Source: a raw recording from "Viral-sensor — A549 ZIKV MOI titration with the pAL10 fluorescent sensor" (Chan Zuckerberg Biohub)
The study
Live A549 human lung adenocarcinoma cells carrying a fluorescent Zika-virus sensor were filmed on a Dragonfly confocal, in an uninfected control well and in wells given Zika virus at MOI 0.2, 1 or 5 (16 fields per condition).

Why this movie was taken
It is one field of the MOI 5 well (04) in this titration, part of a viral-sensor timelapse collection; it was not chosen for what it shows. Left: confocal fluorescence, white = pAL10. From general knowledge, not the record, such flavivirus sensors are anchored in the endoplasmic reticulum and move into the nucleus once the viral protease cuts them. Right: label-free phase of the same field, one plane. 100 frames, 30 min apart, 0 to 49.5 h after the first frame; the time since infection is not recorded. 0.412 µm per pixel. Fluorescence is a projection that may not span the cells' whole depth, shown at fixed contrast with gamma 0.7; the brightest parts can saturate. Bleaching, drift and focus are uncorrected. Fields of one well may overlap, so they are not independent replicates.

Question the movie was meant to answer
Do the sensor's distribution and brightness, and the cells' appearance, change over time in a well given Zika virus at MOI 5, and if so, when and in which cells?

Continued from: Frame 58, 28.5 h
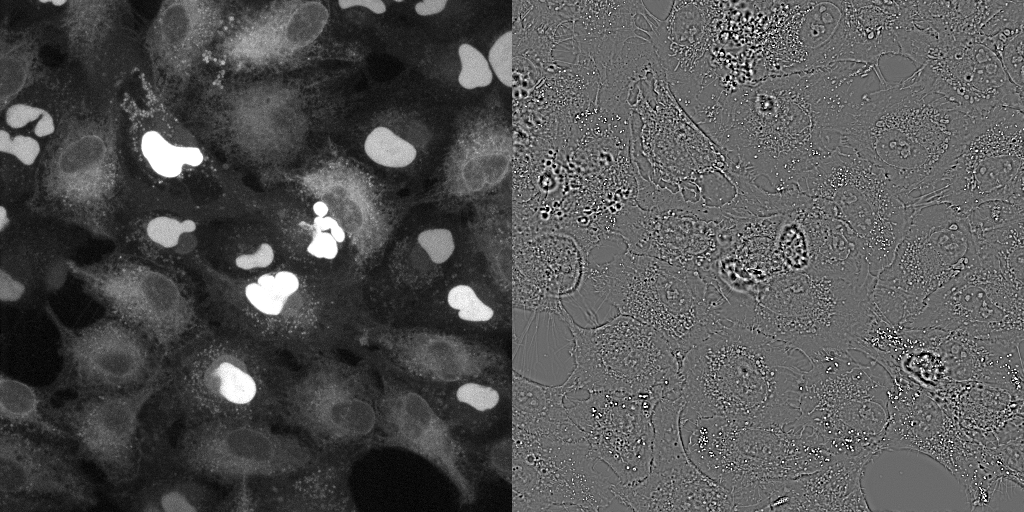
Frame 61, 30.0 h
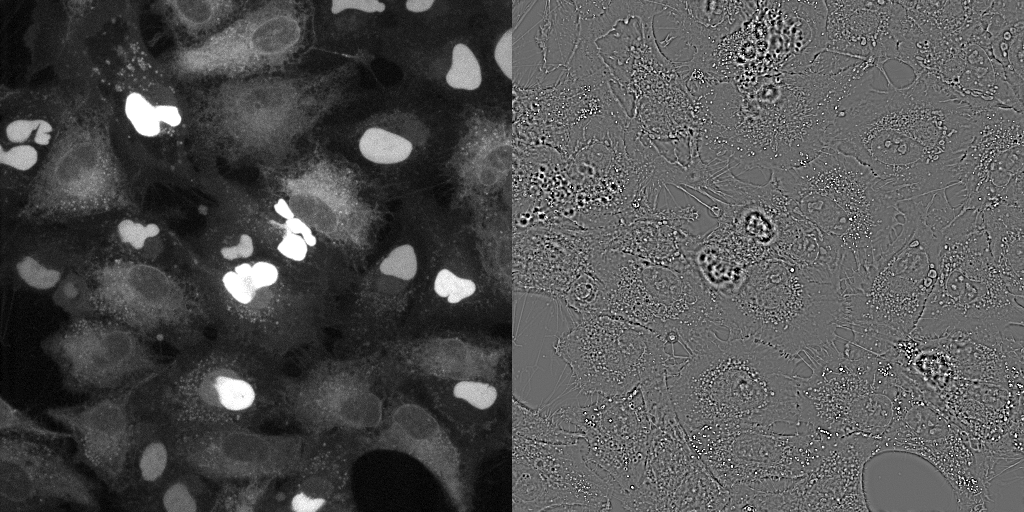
The rounded cell at the left has probably divided. By 29.5 h two small dim bodies occupy its place, and by 30 h one of them holds a small nucleus just brighter than its cytoplasm, as expected if already cleaved fragment is being re-imported through a re-formed envelope; the other daughter cannot be followed. The larger filled nucleus now beside it is not a product of this division: it belongs to a neighbour that has moved in from the left edge.

No new cell clearly dies. The multilobed nucleus just below centre opens around its smooth domain at 29 to 29.5 h, then its lobes close together again by 30 h without obvious loss of signal. Its envelope therefore seems pliable but intact. The brightest left-hand cell keeps migrating upward, its nucleus now carrying a pinched side lobe.

Two filled nuclei newly visible near the lower edge need not be new switches: the brighter probably moved in from outside the field, and the other cannot be traced back. Several neighbours still keep dim, rimmed nuclei.

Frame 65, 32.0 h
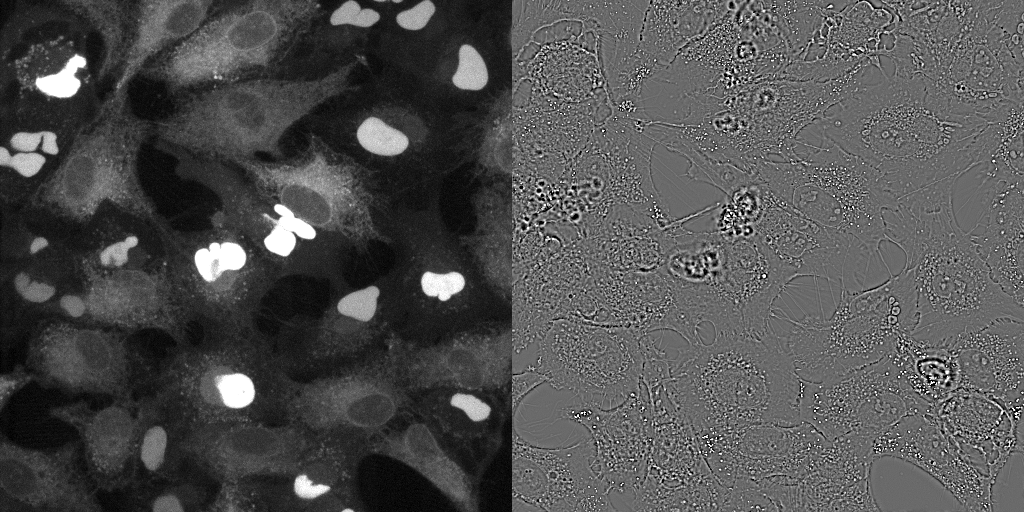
The sheet is losing cohesion faster than it repairs itself, and one switched cell loses nuclear containment and probably dies. It is the surviving sister beside the brightest multilobed nucleus, whose twin fragmented at 26.5 h. Its filled nucleus is distinct at 30.5 h; at 31 h a streaked remnant sits in a wedge of smoothly brightened cytoplasm, and by 31.5 h the nucleus is gone, with a small dim body at the gap edge that fades. Cleaved fragment probably escaped through a failing nuclear envelope before the cell collapsed. Some smooth, diffuse signal persists next to the gap, so a surviving cell without nuclear containment is not excluded.

A sharply bordered gap opens here from 30.5 h. Other spaces with retraction fibres open below centre and to the right, so contraction and migration now outpace spreading.

At the left, the small daughter nucleus seen at 30 h brightens into a clear filled nucleus, strengthening the reading of mitosis. The brightest left-hand cell keeps migrating. At the lower right, a filled nucleus becomes notched as its cell's outline contracts and ruffles, possibly early injury, but it retains its fragment. Several neighbours still keep dim, rimmed nuclei.

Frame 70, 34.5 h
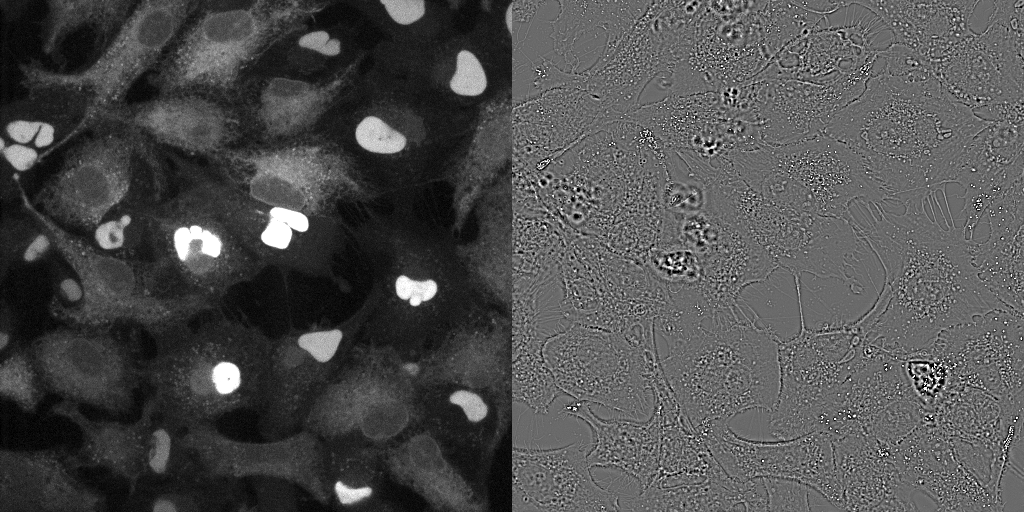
The sheet combines division, repair and further retraction, with no clear new death. The upper dim-nucleus cell rounds up at 32.5 h, becomes two daughters by 33 h and flattens with nuclei no brighter than the surrounding ER. This is another division without appreciable pAL10 filling, so these cells probably contain little cleaved sensor.

The gap on the left shrinks from 32.5 h and is largely covered by 34.5 h, partly by flat cytoplasm with smooth, diffuse signal. No filled nucleus returns there, which argues against mitosis as the explanation for the nucleus lost at 31 h. The opening below centre meanwhile widens between stretched fibres.

A moderately filled nucleus on the left closes into a ring around a dark domain while the brightest multilobed nucleus opens into a horseshoe, so envelopes keep remodelling without losing fragment. The brightest left-hand cell passes out of view by 34 h; its nucleus shows as two separate bright pieces at 32.5 h, so its fate cannot be followed. The lower-right cell's ruffling subsides for now and its nucleus stays filled.

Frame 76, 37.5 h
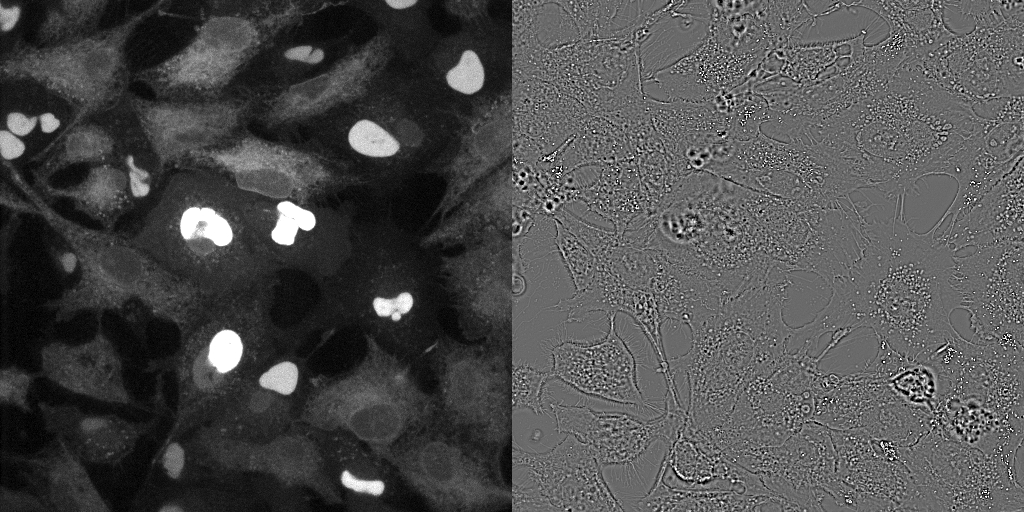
Switched cells are lost at two places. At the lower right, a pAL10-filled nucleus is distinct at 35 h, then gone by 35.5 h as the cell appears as a large rounded body; by 36 h it is a granular, blebbed cluster that does not recover. Envelope failure with swelling and lysis is plausible, while lasting debris argues against mitosis. This is probably the cell that contracted and ruffled at 32 h, so that could have been early injury. At the left margin, a larger filled nucleus present at 37 h is absent at 37.5 h, where open space now lies; that cell has died or withdrawn beyond the edge.

Also on the left, a dim-nucleus cell rounds, becomes two daughters by 36.5 h and starts to flatten by 37.5 h without strong nuclear filling, again consistent with little cleaved sensor.

The opening below centre has largely closed by 37.5 h as cells with saturated nuclei spread into it, so high cleaved-sensor signal does not preclude motility. One of these nuclei elongates against its smooth domain without losing fragment. At the lower left, new gaps open between taut processes; one contracting dim-nucleus cell has lost its nuclear outline around a dark centre by 37.5 h and is probably entering mitosis.

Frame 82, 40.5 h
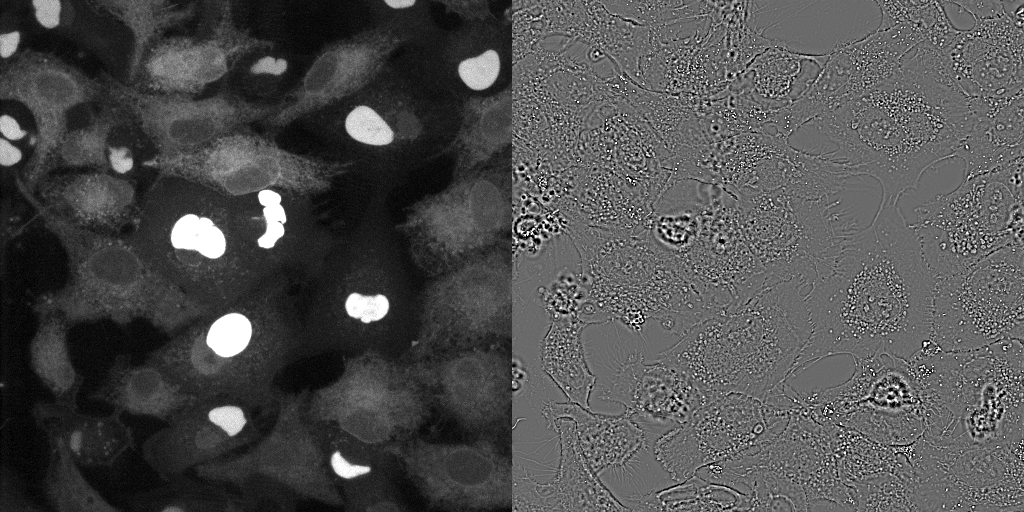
Loss and renewal occur side by side at the left. A small, moderately pAL10-filled nucleus, probably the daughter nucleus that re-formed near 30 h, stays distinct through 39 h, then at 39.5 h breaks into several bodies as its cell becomes a blebbed cluster. The signal has faded by 40.5 h. This resembles apoptotic fragmentation followed by fragment leakage, again in a cell that was not among the brightest. Another refractile cluster appears at the left margin at 38 h, where a larger filled nucleus was last seen at 37 h, so that cell probably died too.

Just below, the dim-nucleus cell that was entering mitosis is pinching in two at 38 h, and its daughters spread without nuclear filling by 40.5 h. The granular cluster later over one daughter drifts in from the left margin while its nucleus stays rimmed, so it is probably debris.

The brightest switched cells survive. The right-hand central nucleus stretches into a chain of lobes, its neighbour closes around its notch, and the oval nucleus below enlarges and rounds, all retaining cleaved fragment. Cells seal the small opening between them by about 39.5 h, while a gap widens at the top.

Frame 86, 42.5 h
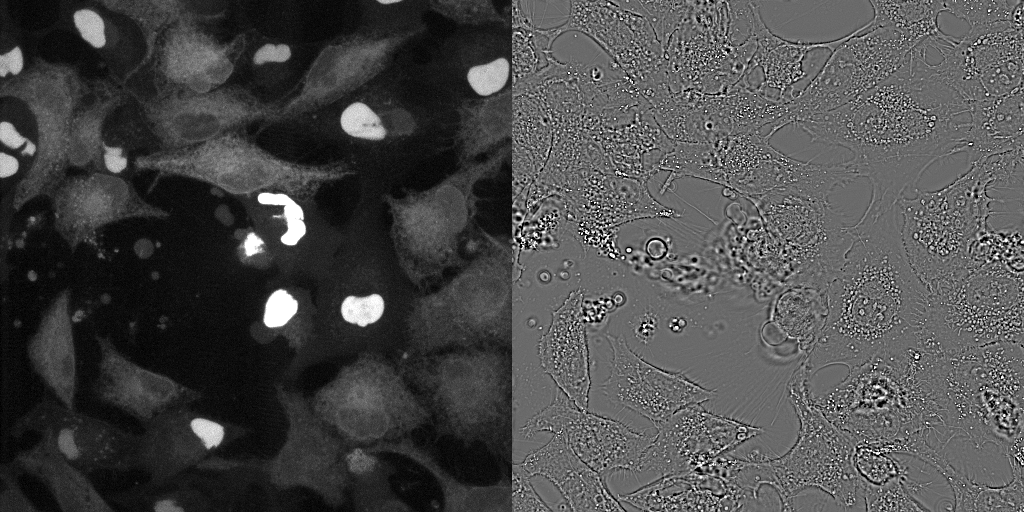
Death now reaches several of the brightest switched cells at once, and a large hole opens in the sheet. The nucleus that had closed around its notch still fills with pAL10 at 42 h. By 42.5 h it has collapsed into a small, irregular bright body and its spread cytoplasm has retracted into rounded blebs and a refractile clump. Over the same half hour, the cell below with the oval nucleus contracts into a rounded body with large, smooth blebs. Its nucleus shrinks but keeps much of its fragment, so cell collapse can precede nuclear leakage. Near-simultaneous failure beside an earlier death suggests shared timing or lost neighbour support, though this is a guess.

That earlier death was a cell with a dim, rimmed nucleus, intact at 40.5 h and blebbed debris by 41 h. Detectable cleavage is therefore not required for death; undetected infection or bystander injury could explain it.

Near the lower edge, a crescent-shaped filled nucleus disperses by 41.5 h as its cell rounds, leaving a shrunken, granular body, more like death than mitosis. The chain-like nucleus bends into a hook but retains its fragment.

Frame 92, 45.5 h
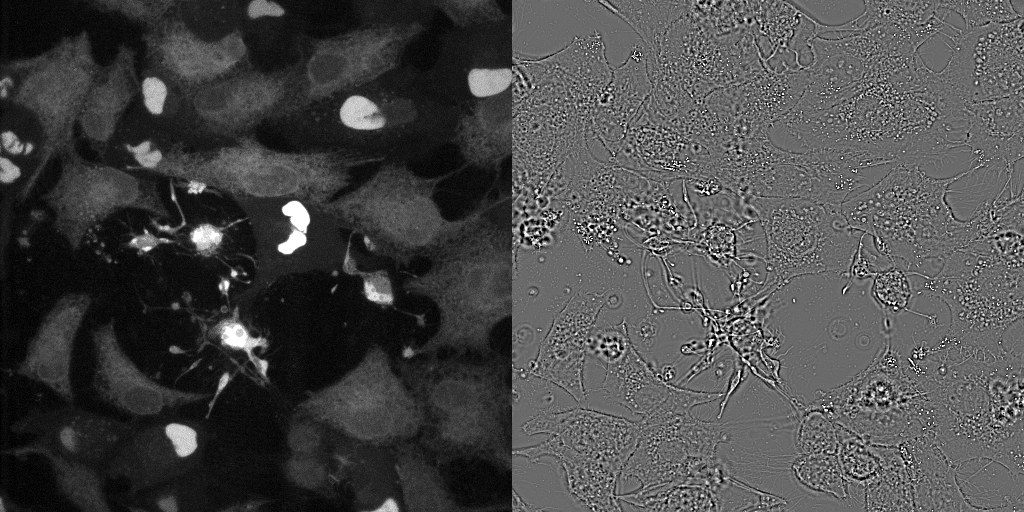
Collapse spreads to a third strongly switched cell beside the hole. At 42.5 h it is still flat with a notched, pAL10-filled nucleus; by 43 h its body contracts and blebs, and by 43.5 h the bright signal caps a dim domain inside a rounded remnant.

The two cells that collapsed earlier send out thin, beaded, branching processes from about 43.5 h, and the third grows a few by 44.5 to 45 h. They resemble the beads-on-a-string protrusions of apoptotic monocytes, a form not found in the squamous and cervical epithelial cells tested in that study (PMC4490561), so apoptosis is a fair but unproven reading here; retraction fibres left by the shrinking cells may also contribute. pAL10 fills these processes as well as the cell bodies, so cleaved fragment has probably escaped the nuclei while plasma membranes remain sealed enough to hold it, unlike the rapid fading in earlier deaths. The second body's brief disappearance at 43 h was probably loss of focus, as it returns smaller and rounder.

The hooked nucleus between them shortens but keeps its fragment in a flat cell. Below the hole, a dim-nucleus cell rounds at 45 h and two dim bodies follow, probably another division without nuclear filling.

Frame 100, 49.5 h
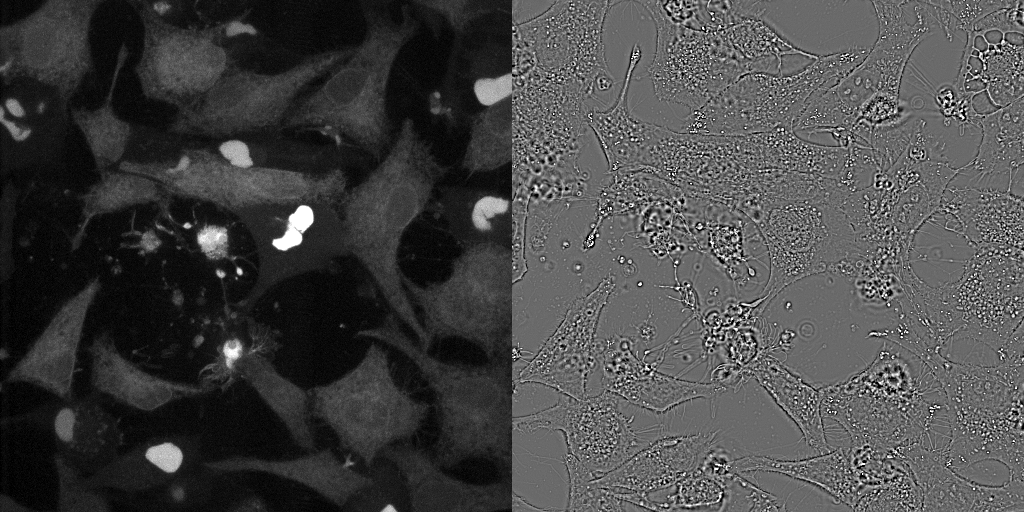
A fourth strongly switched cell dies, separating loss of nuclear containment from final leakage. The notched, pAL10-filled nucleus at the upper right is intact at 45.5 h. By 46 h its cell has contracted and pAL10 fills the cytoplasm around a small, streaked nuclear remnant, much like the cell lost at 31 h; by 47 h the rounded body is dim. The nuclear envelope probably failed first, then the plasma membrane. The third collapsed cell beside the hole also fades by 46 h. The first two process-bearing bodies keep bright cores while many branches fade.

At the upper right edge, large clear vacuoles are visible from about 47.5 h and expand, probably in the cell with the saturated nucleus. Zika causes paraptosis-like, ER-derived vacuolation in other cells (PMC6971992), but their origin here is unknown.

The hooked nucleus pinches into two touching lobes yet keeps its fragment in a flat cell, while the apparent daughters below the hole spread without nuclear filling. The film ends with switched survivors, dim-nucleus cells and debris together. Cleavage began around 10 h and was uneven; nothing in the film reports infection directly, so the cause of each death remains an inference.

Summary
A549 cells make pAL10 as an apparently ER-held sensor. Viral protease should cut it free to enter nuclei. From 0 to about 9 h, the mesh-like ER and rimmed, dim nuclei indicate mostly uncut sensor while cells divide and migrate. The first convincing interphase switch occurs at 10 to 11 h. By 17 h many nuclei are filled, and the strongest responders have cytoplasmic puncta. Many filled nuclei become notched or lobed around smooth, probably ER-rich domains, yet keep their fragment. Switched cells can divide and reimport it, whereas several dim-nucleus cells divide without filling.

Clear deaths begin at 19.5 to 20.5 h and remain asynchronous, even between two sisters born at 16 h. Cells shrink and bleb, and nuclear signal often disappears within an hour. Neighbours initially close the gaps, so cells cover about 96% of the field near 27 h, but from about 31 h retraction often outpaces repair. At 42.5 to 47 h several strongly switched cells collapse, opening a large hole, and coverage ends near 60%. Switched survivors, dim-nucleus cells and debris remain at 49.5 h.

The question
This movie answers the question partly. Sensor distribution clearly changes in a subset of cells: nuclei are dim and rimmed at 0 h, many are filled at 17 h, and uneven responses persist at 25.5 and 34.5 h. Nuclear brightness rises strongly in responders. Typical cell signal falls by about two thirds over the film, but it also falls by roughly two fifths in uninfected fields, so bleaching or falling expression explains part of the dimming. Nuclei deform from about 15 h, and death follows from 19.5 h, mostly in switched cells but also in some with little or no detectable switch.

In the sampled frames of three uninfected fields, nuclei stay oval and dimmer than their ER through 49.5 h, and cell cover rises throughout despite occasional debris. A second MOI 5 field of the same well begins switching at a similar time. The switch and the loss of cells are therefore associated with the infected well. Some uninfected cells also carry bright puncta, so puncta alone do not mark infection. The comparison is one well against another, the uninfected fields start sparser, and no independent marker shows which cells are infected, so Zika as the cause of each death remains an inference. The one MOI 1 field examined goes blank after the start and cannot give a dose comparison.

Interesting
Smooth domains sit inside nuclear notches at 17, 25.5 and 34.5 h. They could be viral replication compartments pressing on a pliable envelope. Deformation is certain; its cause is not. Stain for double-stranded RNA, NS3, ER and lamin, and examine by electron microscopy. Perturbing microtubules would test pulling, since in other cells Zika's ER clusters still move toward the nucleus without them (PMC10754076).

Dim-nucleus cells still divide late, and about ten living filled nuclei remain at 49.5 h against about twenty at 17 h. Cells with little cleavage may be replacing those lost, perhaps because they escaped infection or mounted an interferon response, which protects A549 cells from Zika-induced apoptosis (PMC7349056). I am only moderately sure of the trend, since cells cross the field edge and another field of this well keeps many filled nuclei. Track lineages, then stain for NS3 and interferon-induced proteins, with and without JAK inhibition.

Dying cells lose the fragment differently: some fade within an hour, while three send it into beaded processes from about 43.5 h and two of these still hold it in their cores at 49.5 h. Different death pathways, or stages of one, could explain this. I am confident of the difference but not the mechanism. Image caspase-3/7 and membrane-impermeant dye uptake, with caspase or necroptosis inhibitors.

